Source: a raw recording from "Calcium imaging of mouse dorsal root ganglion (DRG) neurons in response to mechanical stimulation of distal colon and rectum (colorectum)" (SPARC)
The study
The authors removed mouse colorectum with its nerves and T12 to S1 ganglia attached, kept the tissue in warm Krebs solution, and imaged whole ganglia while stimulating the colorectum mechanically (distension, mucosal shear) and chemically, to map which sensory neurons respond and where they lie.

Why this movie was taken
It is one of many recordings across ganglia, stimuli and apparent layers ("lyr" in file names); nobody chose it for what it shows. It is the S1 ganglion of a female, 16.7 weeks, saline group. The stimulus, read from the file name, is probably graded distension (15 to 60 mmHg); onset times are not recorded. VGLUT2 sensory neurons express GCaMP6f (brighter when calcium rises); only a small share of a ganglion's neurons serve the colon. Top: widefield fluorescence, reduced in size. Bottom: same field, aligned, each spot's rise over baseline relative to its surroundings (black none, white 6%), lightly smoothed; it hides field-wide changes, and movement, focus shifts, debris or dust can light it up. 175 frames, one in 12 kept, about 35 s (estimated from this mouse's other recordings); brief events may be missed. Scale unknown.

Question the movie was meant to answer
Do any neurons in this ganglion change calcium during the recording, and if so which, when and how?

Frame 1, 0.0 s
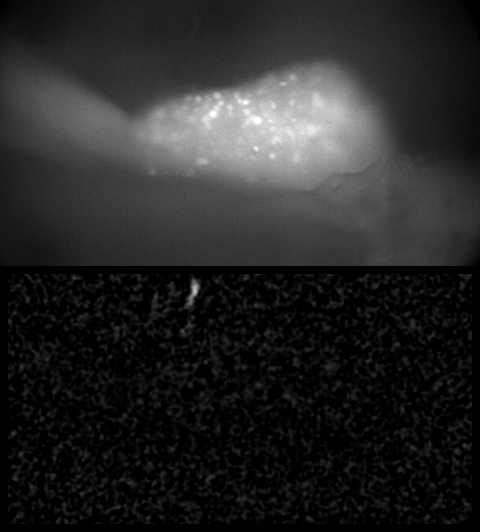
The S1 ganglion houses the cell bodies of pseudounipolar sensory neurons, each with one axon that splits into a branch to the periphery and a branch to the spinal cord. A minority send their peripheral branch to the colorectum, at this level mainly through the pelvic nerve. From other work, stretch of the gut wall opens mechanosensitive channels in their endings; spikes travel up the axon, invade the cell body and open voltage-gated calcium channels, so GCaMP6f brightens within a fraction of a second and fades more slowly as calcium is cleared. Graded distension, if that is the stimulus, should therefore pick out a few scattered cell bodies, with low- and high-threshold afferents joining at different pressures.

At the start the ganglion looks quiet. Dozens of cell bodies stand out, many crowded along one edge, while a paler nerve or root tapers away from one end. Their steady glow does not mean firing: it probably reflects differences in GCaMP6f level, resting calcium and depth, with deeper cells blurring into haze. Over the ganglion, the rise-over-baseline map shows only noise-like speckle. Its one strong signal is an elongated streak in the dark area beyond the ganglion's edge, where no cell bodies are visible, so it is probably drifting debris or movement rather than a neuron.

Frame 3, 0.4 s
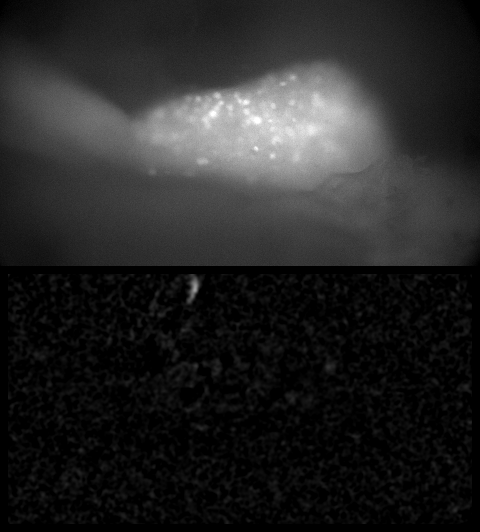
The ganglion's neurons still look quiet: no cell body shows a clear calcium rise over these 0.4 s. GCaMP6f in a strongly firing cell could brighten within this time, so either the stimulus has not begun or it has not yet recruited a detectable colonic afferent here.

Faint arcs have appeared among the crowded cell bodies near the narrow end, some around darker gaps. Calcium entering a cell body should light up a compact, cell-sized spot, so these arcs more likely reflect a slight shift or change of focus of the tissue. A weak patch toward the broad end persists but barely exceeds the noise. It could be slow calcium change in a deep, blurred cell, but it is too faint to call a response.

The streak outside the ganglion stays almost in place, changing only slightly in shape, so if it is debris it is drifting very little. Its location still argues against a neuron.

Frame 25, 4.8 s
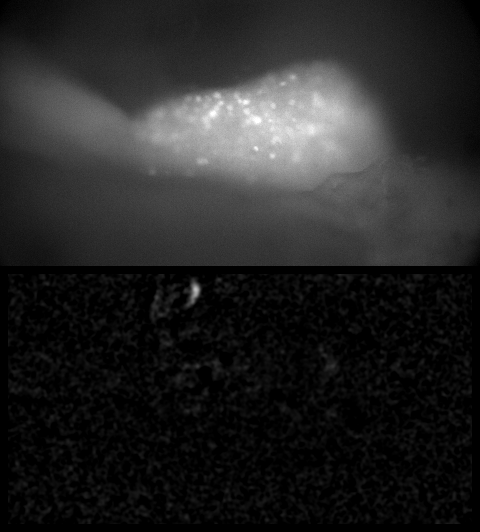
The ganglion's neurons stay almost quiet over these 4.4 s, with one small exception. A compact, cell-sized spot deep toward the broad end brightens by about 3% near 0.8 to 1.0 s and is back at rest by about 2.4 s. In this kind of preparation a single spike raises GCaMP6f in the cell body by about 3% or more and the signal usually returns to baseline within 1 to 2 s (PMC6513768), so one or a few spikes could explain it. No other cell joins, which suits spontaneous firing better than a pressure step. The separate weak patch at the broad end stays near one level, without the quick rise of a spike burst.

The rest of the changing signal lies mostly outside the ganglion. By 1.2 s a curved band links the streak to the ganglion's edge near the narrow end; it has largely faded by about 2.6 s, and a weaker version returns at 4.0 s. This back-and-forth corrects the earlier idea that the streak barely moves, and suits a loose strand or debris swaying in the bath. The arcs among the crowded cells come and go without filling any cell body, so slight tissue motion or blur explains them better than calcium.

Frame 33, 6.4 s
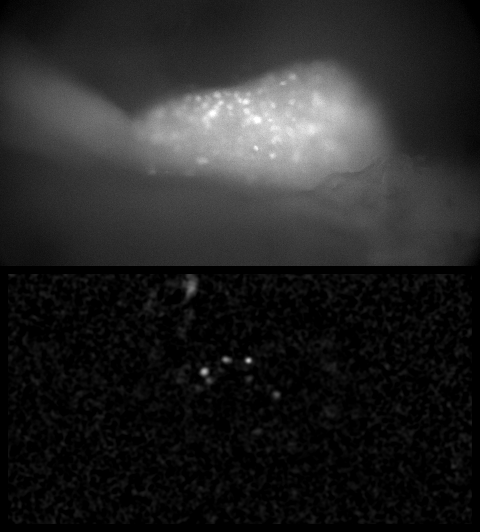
The first neurons now respond. One cell body in the crowded group starts to brighten at 5.2 to 5.4 s and climbs through 5.8 s. Between 5.8 and 6.2 s a second, larger cell, an elongated spot that may be two touching cells, and several weaker cells join it, one of them deeper into the ganglion. All are still lit at 6.4 s, so calcium is entering at least as fast as it is cleared, probably because spikes keep arriving.

The whole ganglion also starts to shift slightly from about 5.4 s, and jumps at 6.0 s as most cells join. The movement cannot itself have produced the signals: the responders are not the cells that glow brightest at rest, and dozens of those bright resting cells change by less than about 1%, whereas the responders rise by several percent. More likely the filling gut tugs on the attached nerve as it stretches the endings, which would make this the start of a pressure step.

The stagger then probably reflects different stretch thresholds as pressure builds. Conduction delay over a few centimetres of nerve, about 0.1 s even in slow C-fibres, seems too short.

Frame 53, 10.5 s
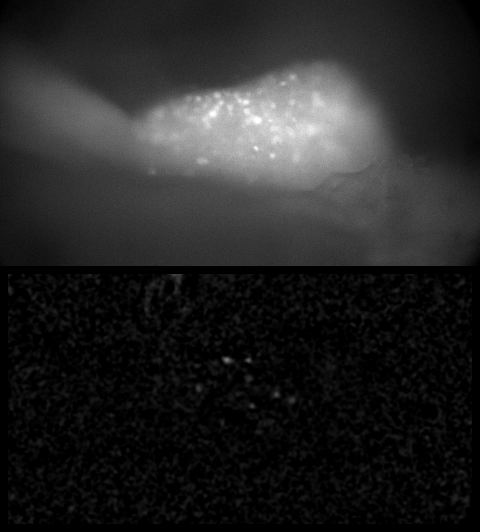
The responding neurons hold their calcium for about 4 s and then quiet, each at its own pace. Most stay lit until about 9.1 s. In DRG cell bodies GCaMP6f usually returns to baseline within 1 to 2 s of a spike (PMC6513768), so spikes probably kept arriving. The first cell to respond sags from its peak by more than half by 9.7 s. The round cell nearest the narrow end eases from about 9 s and falls steeply between 9.7 and 10.5 s, as does the weaker cell touching it. A third cell beside them remains faintly lit, and the elongated spot keeps most of its rise. The deeper cell barely declines.

The early sag of some cells while others hold suggests adaptation of stretch-sensitive endings to a steady stimulus. The final fall brackets a small jump of the tissue back toward its starting position at 10.3 s, so pressure was probably released then, after roughly 5 s.

Three fainter, cell-sized spots are candidates. One, farthest from the crowded edge, holds a rise of about 2% from 7.8 s. Two others, one of them toward the broad end, emerge from 9 to 10 s, as the rest fade. They need to recur to count.

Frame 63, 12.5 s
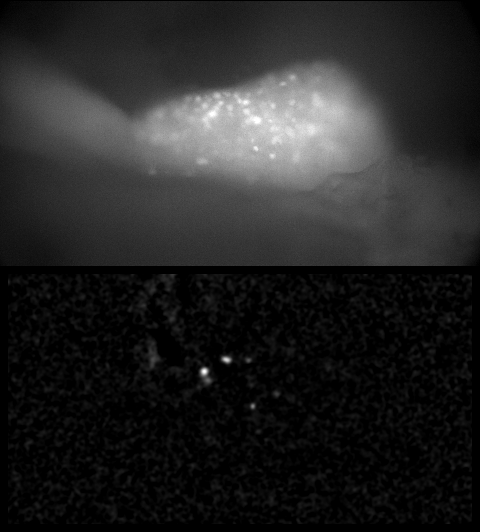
The same neurons are now responding a second time, so the earlier quieting was a pause. In the pause the round cell and the first cell to respond return almost to rest, but the elongated spot does not: it drops out of the rise map by about 11.3 s, yet its fluorescence stays roughly 5% above its starting level, so it is only half cleared when it turns upward at about 11.7 s. The round cell climbs from 12.1 s and is the brightest responder by 12.5 s, with the weaker cell touching it. So steep a rise after silence suggests a fresh volley of spikes.

The tissue jumps again at 12.1 s, in the same way as at the first onset, while cells that glow brightly at rest do not change. A second pressure step is therefore the likeliest cause. A gut-wall contraction is less likely if the bath contains nifedipine, as in a published version of this preparation (PMC6513768).

The deeper cell of the first response dips to a low level near 11.9 s and returns. One of the faint candidates behaves differently: a small deep cell stays lit through the whole pause and strengthens to about 4% by 12.5 s, so it now counts as a responder, active partly when the others rest. The candidate toward the broad end remains too faint to count.

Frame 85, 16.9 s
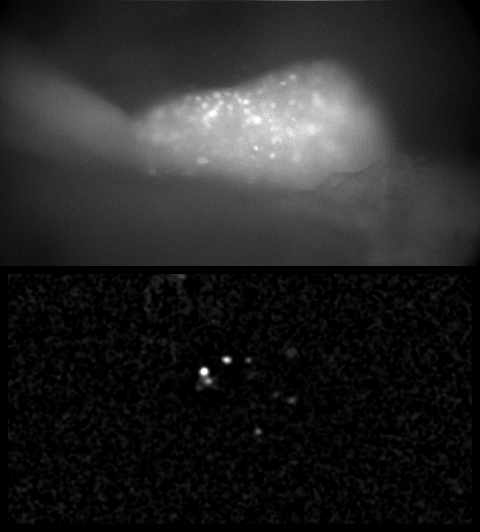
The second response has become sustained, and the neurons differ in how they hold it. The round cell nearest the narrow end reaches the top of the rise scale by 13.3 s and stays there through 16.9 s; its uncapped fluorescence shows a plateau of about 15%, more than twice its first response, sagging only slightly. GCaMP6f should fade within that time without new calcium entry, so spikes probably kept arriving. A slowly adapting afferent at a higher pressure step would behave this way, and pelvic muscular afferents are known to adapt slowly to maintained distension (PMC6288476).

The elongated spot stays lit but fluctuates, and its neighbour, the first cell to respond originally, drops out by 13.3 s and returns at about 16.1 s, possibly through intermittent firing.

Deeper in the ganglion, the cell that joined the first response holds near 5% and begins to ease only after 16 s. The small deep cell that stayed lit through the pause instead fades to the noise by about 16.5 s. The cell farthest from the crowded edge, only weakly lit in the first response, climbs from about 13.3 s to 5% and persists, so it is a real responder that may prefer stronger stretch. The candidate toward the broad end reappears at 16.5 to 16.9 s. Such opposite courses argue against a shared focus shift.

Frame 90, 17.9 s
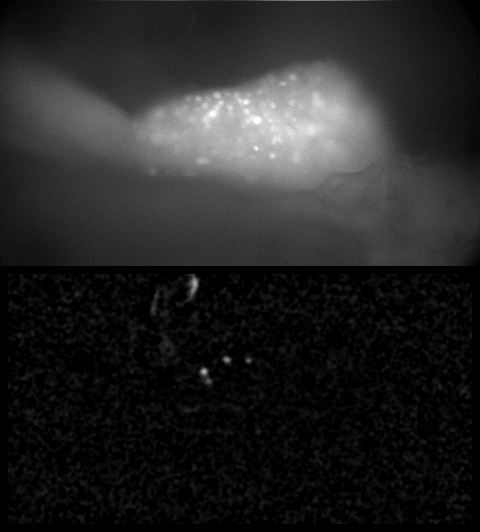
The second response is now ending: calcium clearance is overtaking entry in most of the active neurons. The round cell nearest the narrow end, held at a plateau for over 3 s, falls clearly below it by 17.3 to 17.7 s and keeps dimming, as do the elongated spot and, more slowly, the weaker cell touching the round one. A decline over about a second suits GCaMP6f after spiking has slowed or stopped. The elongated spot's neighbour instead brightens slightly until about 17.5 s before easing, so it probably kept firing a little longer.

The cell farthest from the crowded edge weakens, and the deeper cell of the first response dims with the rest. The candidate toward the broad end fades from about 3% to near 1%.

The fading begins as the tissue springs back at 16.9 s, almost 5 s after the jump that accompanied the onset. That timing points to falling pressure in the gut rather than adaptation alone. The loose material moves again beyond the edge, but cells that are bright at rest keep their brightness, so movement or a focus change does not explain the decline.

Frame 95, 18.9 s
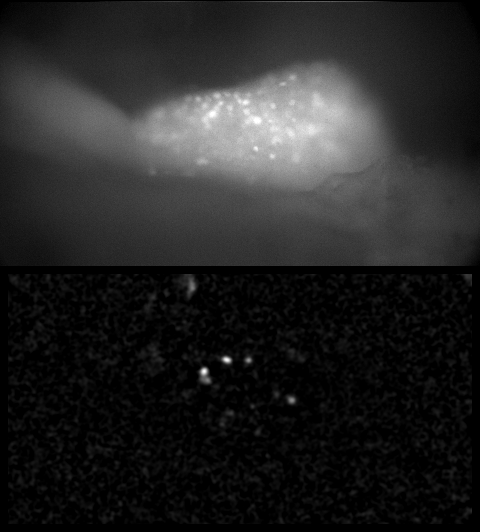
The neurons are being driven a third time before calcium has returned to baseline. The round cell nearest the narrow end and the elongated spot keep dimming until about 18.3 s as clearance outpaces entry, but both still sit well above rest, near 6% and 9%, when they turn upward between 18.5 and 18.7 s. By 18.9 s both are climbing steeply, probably from a renewed volley of spikes. The deeper cell of the first two responses rises with them, and the elongated spot's neighbour changes much less.

The cell toward the broad end, so far only a faint candidate, brightens from 18.5 s and reaches about 5% by 18.9 s, well above its earlier flickers. It now counts as a responder, and its larger answer to the third drive suggests it may need stronger stretch. Several fainter spots deeper still remain unconfirmed.

The tissue jumps again at 18.5 s, as at the two earlier onsets, so the shared drive is probably another pressure step. The gap since the last release is only about 1.6 s, too short for the largest calcium loads to clear.

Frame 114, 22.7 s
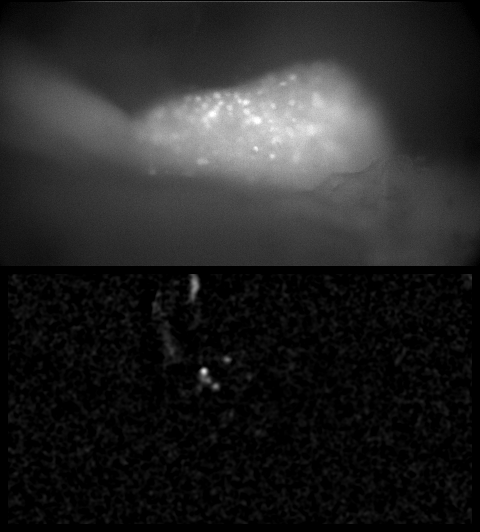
The third response spreads its activity unevenly across the afferents and is now waning, with each neuron leaving on its own schedule. The tissue stays displaced throughout, so pressure is probably still held and the waning is mostly adaptation. The round cell nearest the narrow end returns to the top of the rise scale by 19.5 s and holds there through about 22.1 s, probably because spikes keep arriving, then dims by 22.7 s. The elongated spot declines gradually as clearance overtakes entry, and its neighbour is lost by 20.9 s. The deeper cell of the earlier responses sags from about 5% to 2.5%.

The cell toward the broad end peaks near 19.3 s, dips, brightens again at about 21 s and fades by 22.5 s, as if it fired in two bursts.

One cell beside the round cell's weaker companion runs the other way, emerging around 21.5 s and strengthening to about 4% by 22.7 s while the others fade. Falling drive would not recruit it, so it may have a higher threshold, a different receptive site or a slower calcium rise. Another deep spot, visible from 20.9 to 22.1 s with a peak near 3%, is a probable brief responder. The loose material again reaches the ganglion's edge, but cannot readily explain such opposite changes between nearby cells.

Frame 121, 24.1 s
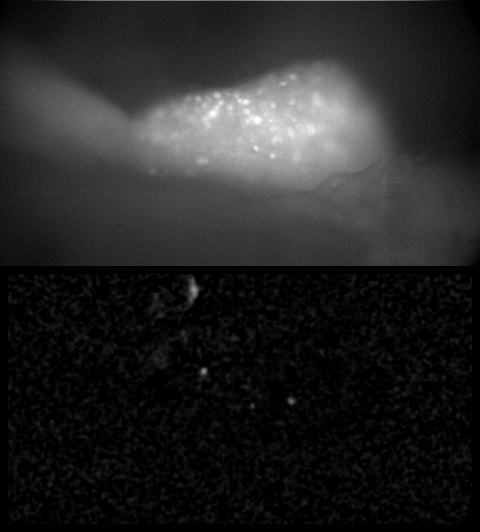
The crowded afferents are quieting, while the cell toward the broad end becomes active again. The round cell and the elongated spot first brighten modestly together until about 23.3 s, consistent with a brief extra burst of spikes. Clearance then overtakes entry as the tissue springs back at 23.3 to 23.5 s, so pressure was probably released then, again after about 5 s. By 24.1 s the elongated spot has left the rise map, but its fluorescence, like the round cell's, is still about 6% above its starting level: calcium is falling, not yet cleared. The round cell's companion and the late-joining cell beside it begin to fade slightly before the release and are almost at rest by 24.1 s, so the late joiner's response lasted only about 2.5 s.

The cell toward the broad end brightens from about 22.9 s to nearly 4% at 24.1 s, its third rise since 18.5 s, and keeps its calcium after the release. It may fire after-discharges, serve a different patch of gut or be spontaneously active; falling pressure alone would not readily recruit it. The small deep cell that stayed lit through the first pause also returns faintly, again while the others rest. Their shared preference for the pauses suggests activity that does not simply follow pressure.

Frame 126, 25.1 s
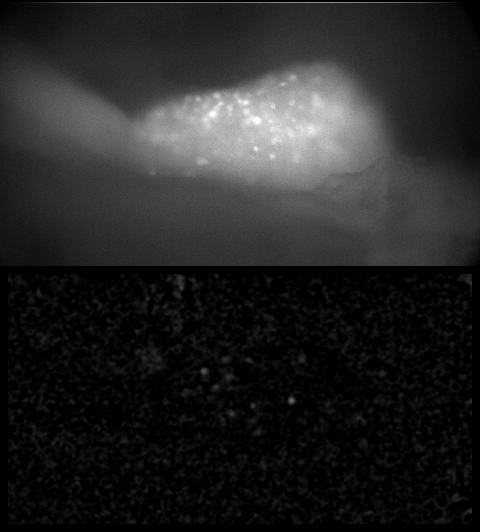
The ganglion is in a low-activity phase, with a few neurons still holding raised calcium. The round cell keeps dimming slowly until about 24.9 s and is still lit at 25.1 s. This is the tail of its third response, with clearance slightly ahead of entry or a little firing continuing. The deeper cell toward the broad end dips near 24.5 s and recovers by 24.9 s, so it is probably still receiving spikes, perhaps intermittently. The faint spot between it and the crowded group, unconfirmed at 24.1 s, stays in place throughout, making it a probable weak responder.

A dim patch near the round cell appears at 24.7 s, and several other faint spots join it at 25.1 s, spread among the crowded cells and deeper. A new stimulus step could recruit several afferents together. But the frame border shifts at the same time, so the tissue has probably moved slightly, which could light many cell edges at once. These spots must strengthen or persist before they count as a fourth response.

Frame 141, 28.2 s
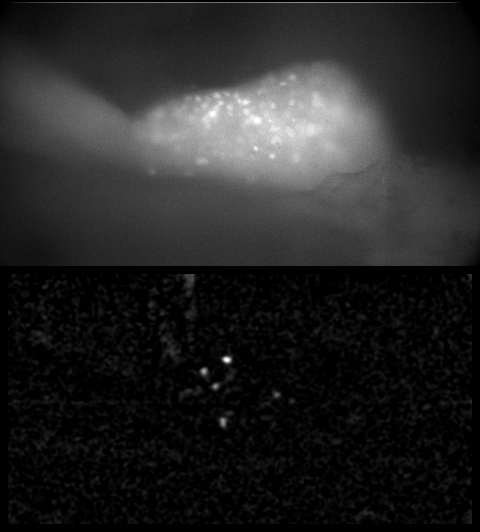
The afferents are responding a fourth time, with a changed balance between cells. Over about 0.6 to 1.2 s after the tissue jump near 25.0 s, the elongated spot climbs from 5% to about 15%, its largest response so far. The late joiner beside the round cell's companion returns at twice its earlier strength, near 5%, and holds there. The deeper cell that took part in all three earlier responses rises to about 5% again. A spot toward the opposite edge, quiet or nearly so until now, reaches 4 to 5%, which would suit a high-threshold afferent.

The tissue moved farther than at the earlier onsets, but displacement does not explain these signals. The jump is complete within a frame or two while the cells keep climbing, and dozens of cells that are bright at rest change by little more than 1%. The dim arcs that appear with the jump are probably dust on the optics.

Other afferents are less well driven. The round cell, strongest in the second and third responses, flickers at 3 to 5% and brightens again only by 28.2 s. The cell toward the broad end peaks near 7% at about 26.6 s, then fades as clearance overtakes entry. The small deep cell of the pauses fades. The gut is probably at a further, higher pressure step, and the afferents encode it with different ranges.

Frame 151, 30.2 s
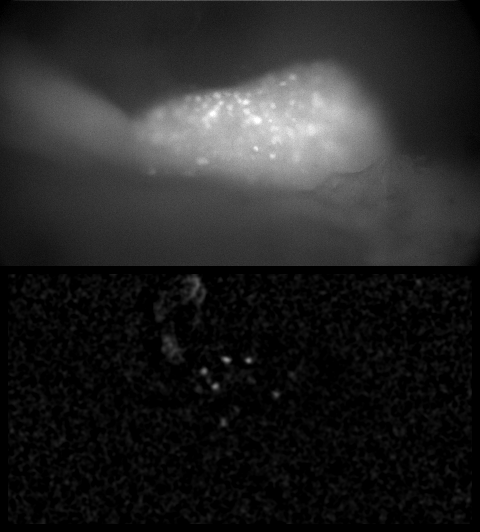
The fourth response continues, and the neuron that fired first in the recording is joining it late. The elongated spot's neighbour, dark or below its resting level since about 25.7 s, brightens from 29.4 to 29.6 s and strengthens through 30.2 s. A climb over about 0.6 s suits calcium entry during repeated spikes. It starts before the tissue springs back at 30.0 s, so neither the movement nor the release of pressure triggered it.

The elongated spot, the late joiner beside the round cell's companion and the deeper cell hold their plateaus until about 29.8 s. The spot toward the opposite edge fluctuates but stays lit. When the tissue returns, probably because pressure is released after about 5 s, the elongated spot and the opposite-edge spot begin to decline smoothly, as calcium clearance predicts, instead of dropping in one step. The deeper cell has hardly changed yet.

The round cell peaks between 28.6 and 29.0 s, dips by 29.4 s and partly recovers, possibly from intermittent firing. Its touching companion is nearly dark at that peak, so the two are not simply sharing light. The cell farthest from the crowded edge brightens again from 28.6 to 29.4 s, a brief return of a known responder. The loose material strengthens beyond the edge, away from the neighbour.

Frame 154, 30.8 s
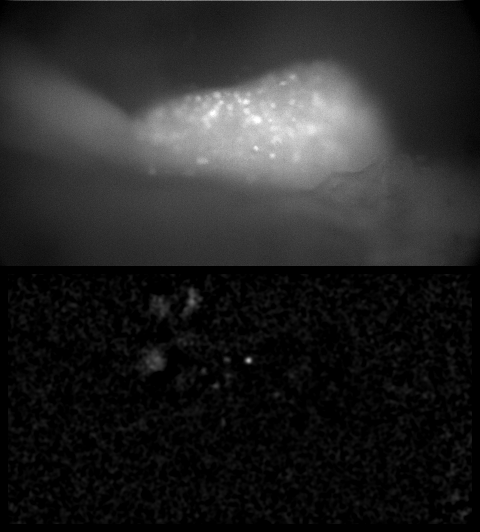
The active neurons are separating: the elongated spot's neighbour is still gaining calcium while nearly all the others lose it. That cell keeps brightening through 30.8 s and is now the strongest spot in the rise map, about 1.2 s after it emerged, so spikes probably keep arriving although the tissue has gone back and pressure has probably fallen. A cell that fires through the release is not simply following stretch.

Around it, the round cell, the late joiner beside its companion, the elongated spot and the spot toward the opposite edge fade together. In the rise map they sink to near the noise by 30.8 s, but their fluorescence declines more slowly: the elongated spot is still about 8% above its starting level, a little over half its plateau. In these cell bodies GCaMP6f usually takes 1 to 2 s to recover after spiking (PMC6513768), so this pace suits clearance after the drive has stopped. The deeper cell eases more slowly still.

The tissue moves a second, smaller step at 30.6 s, probably as the gut finishes emptying. The loose material swings toward the narrow end, away from the lone bright cell, so it cannot explain that signal.

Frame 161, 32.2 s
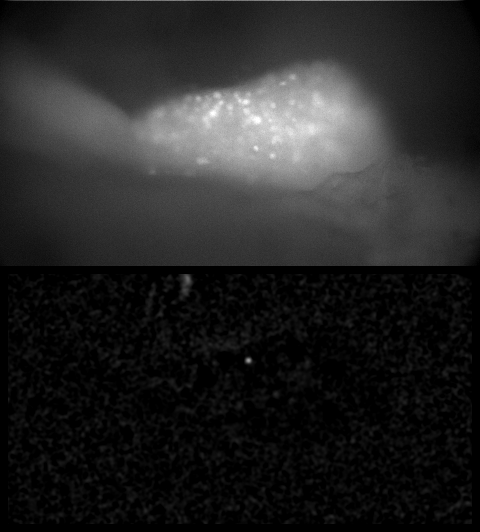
The ganglion's renewed activity has narrowed to one cell, the elongated spot's neighbour, while the other afferents clear their calcium. That cell peaks near 7% at 31.0 to 31.4 s and eases to about 5% by 32.2 s, some 2.6 s after it emerged. GCaMP6f should fade further after a single brief burst, so spikes probably kept arriving, although slow clearance of a large calcium load could also hold the signal up. With pressure apparently released, its persistence suggests after-discharge or spontaneous firing more than slow adaptation to stretch.

The round cell and the late joiner beside its companion sink to within about 1% of rest by 32.2 s. The elongated spot leaves the rise map, but its fluorescence is still falling smoothly through about 3%, and the deeper cell remains near 4%; both look like tails of the fourth response. The dark patches in the rise map at some earlier sites therefore do not mean that calcium has fallen below rest there, and the faint band along the crowded edge is more likely a small tissue or focus change than firing.

Toward the broad end, one or two fainter spots barely exceed the noise. The loose material withdraws from the ganglion while the bright cell stays fixed, further separating the two.

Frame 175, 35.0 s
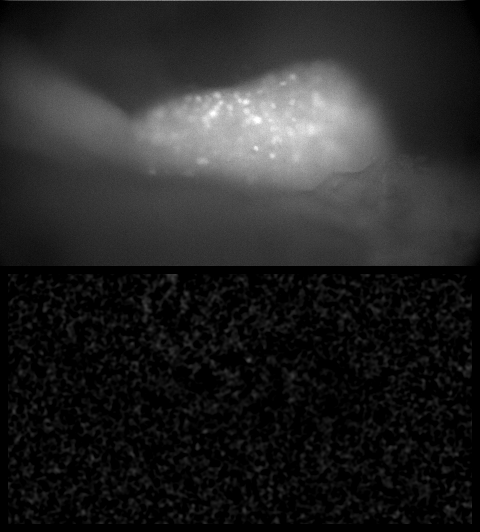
The last active afferent is calming but has not fully returned to rest. The elongated spot's neighbour dims to about 4% by 32.6 s, holds roughly level through 34.0 s, then falls to nearly 3% by 35.0 s, more than 5 s after it emerged. A plateau followed by a faster fall suggests that spikes kept calcium entry close to clearance until about 34 s, then slowed. The elongated spot completes its decline to about 1%, and the deeper cell still sits a little above its starting level, though slow drift could add to that. The loose material weakens without altering any cell.

Toward the broad end, a faint spot strengthens slowly from 33 s to about 1.5% at the end. It is broad and weak, so a slow change in a deep, blurred cell or a focus drift could explain it. No further shared response follows.

Across the recording, a small set of neurons responded in four shared episodes of about 5 s, each beginning and ending with a small movement of the tissue. A related protocol distends the colorectum to 15, 30, 45 and 60 mmHg for 5 s each (PMC6513768), so four pressure steps are the likeliest drive, although pressure itself was not recorded. This suits sparse colonic afferents, some following every step and some only the later ones.

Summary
The S1 ganglion holds sensory cell bodies whose axons reach the gut. Spikes invading a cell body admit calcium, brightening GCaMP6f, and clearance then dims it. Apart from one brief flicker near 1 s, the ganglion was quiet until about 5.2 s. A small set of neurons, many in the crowded group, then responded in four shared episodes: about 5.4 to 10.3 s, 12 to 17 s, 18.5 to 23.4 s and 25 to 30 s. The tissue shifted slightly at the start and end of each. In another distension recording of this ganglion the tissue moves at nearly the same times, farther with each step, whereas in a shear recording it moves only once, for about 22 s. A related protocol uses 5 s steps of 15, 30, 45 and 60 mmHg (PMC6513768), so the episodes are probably four rising pressure steps.

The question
Yes, neurons changed calcium. About ten cell-sized sites did so, by up to about 15%, while 69 cells that are bright at rest averaged under 0.5% change in every episode. Movement or focus therefore cannot account for the responses, including the fourth. The elongated spot (perhaps two cells) and a deeper cell responded to all four steps, the elongated spot most strongly to the last. The round cell was strongest in the second and third steps and weaker in the fourth; its companion did likewise at lower amplitude. The late joiner beside them responded only late in the third step and throughout the fourth, and a spot toward the opposite edge mainly in the fourth. The cell farthest from the crowded edge favoured the second. The elongated spot's neighbour fired first, was mostly quiet in the later parts of the second and third steps and in the fourth, then rose at 29.4 s and outlasted the release. Two more, one small and deep and one toward the broad end, were sometimes active in the pauses. The loose material outside is not neuronal. The pressure was not recorded, so thresholds in mmHg cannot be assigned, and sampling one frame in 12 hides single spikes.

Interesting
1. The cells appear to divide the pressure range. Responses to all four steps suit low-threshold muscular afferents, and responses only to later steps suit high-threshold ones; in published S1 recordings these were 34.8% and 45.5% of colorectal afferents (PMC6513768). Order and history could mimic thresholds, since every step followed a smaller one within 2 s. Moderate confidence. Repeat the steps in random order with longer rests and log pressure on the camera clock.

2. The elongated spot's neighbour and two deeper cells do not simply follow the steps: one starts before a release and outlasts it, others glow in the pauses. After-discharge, a different receptive site or spontaneous firing could explain this. Low to moderate confidence. Record long baselines without stimulation, then cut or block the pelvic nerve.

3. In the shear recording of the same apparent layer, sites matching the elongated spot, its neighbour, the round cell's companion and the deeper cell also brighten. That would suit muscular-mucosal afferents, which the published S1 sample lacked (PMC6513768), but flow may also have stretched the gut, and loose material is bright there. Low confidence. Repeat shear with pressure held constant, then test the same cells with distension.

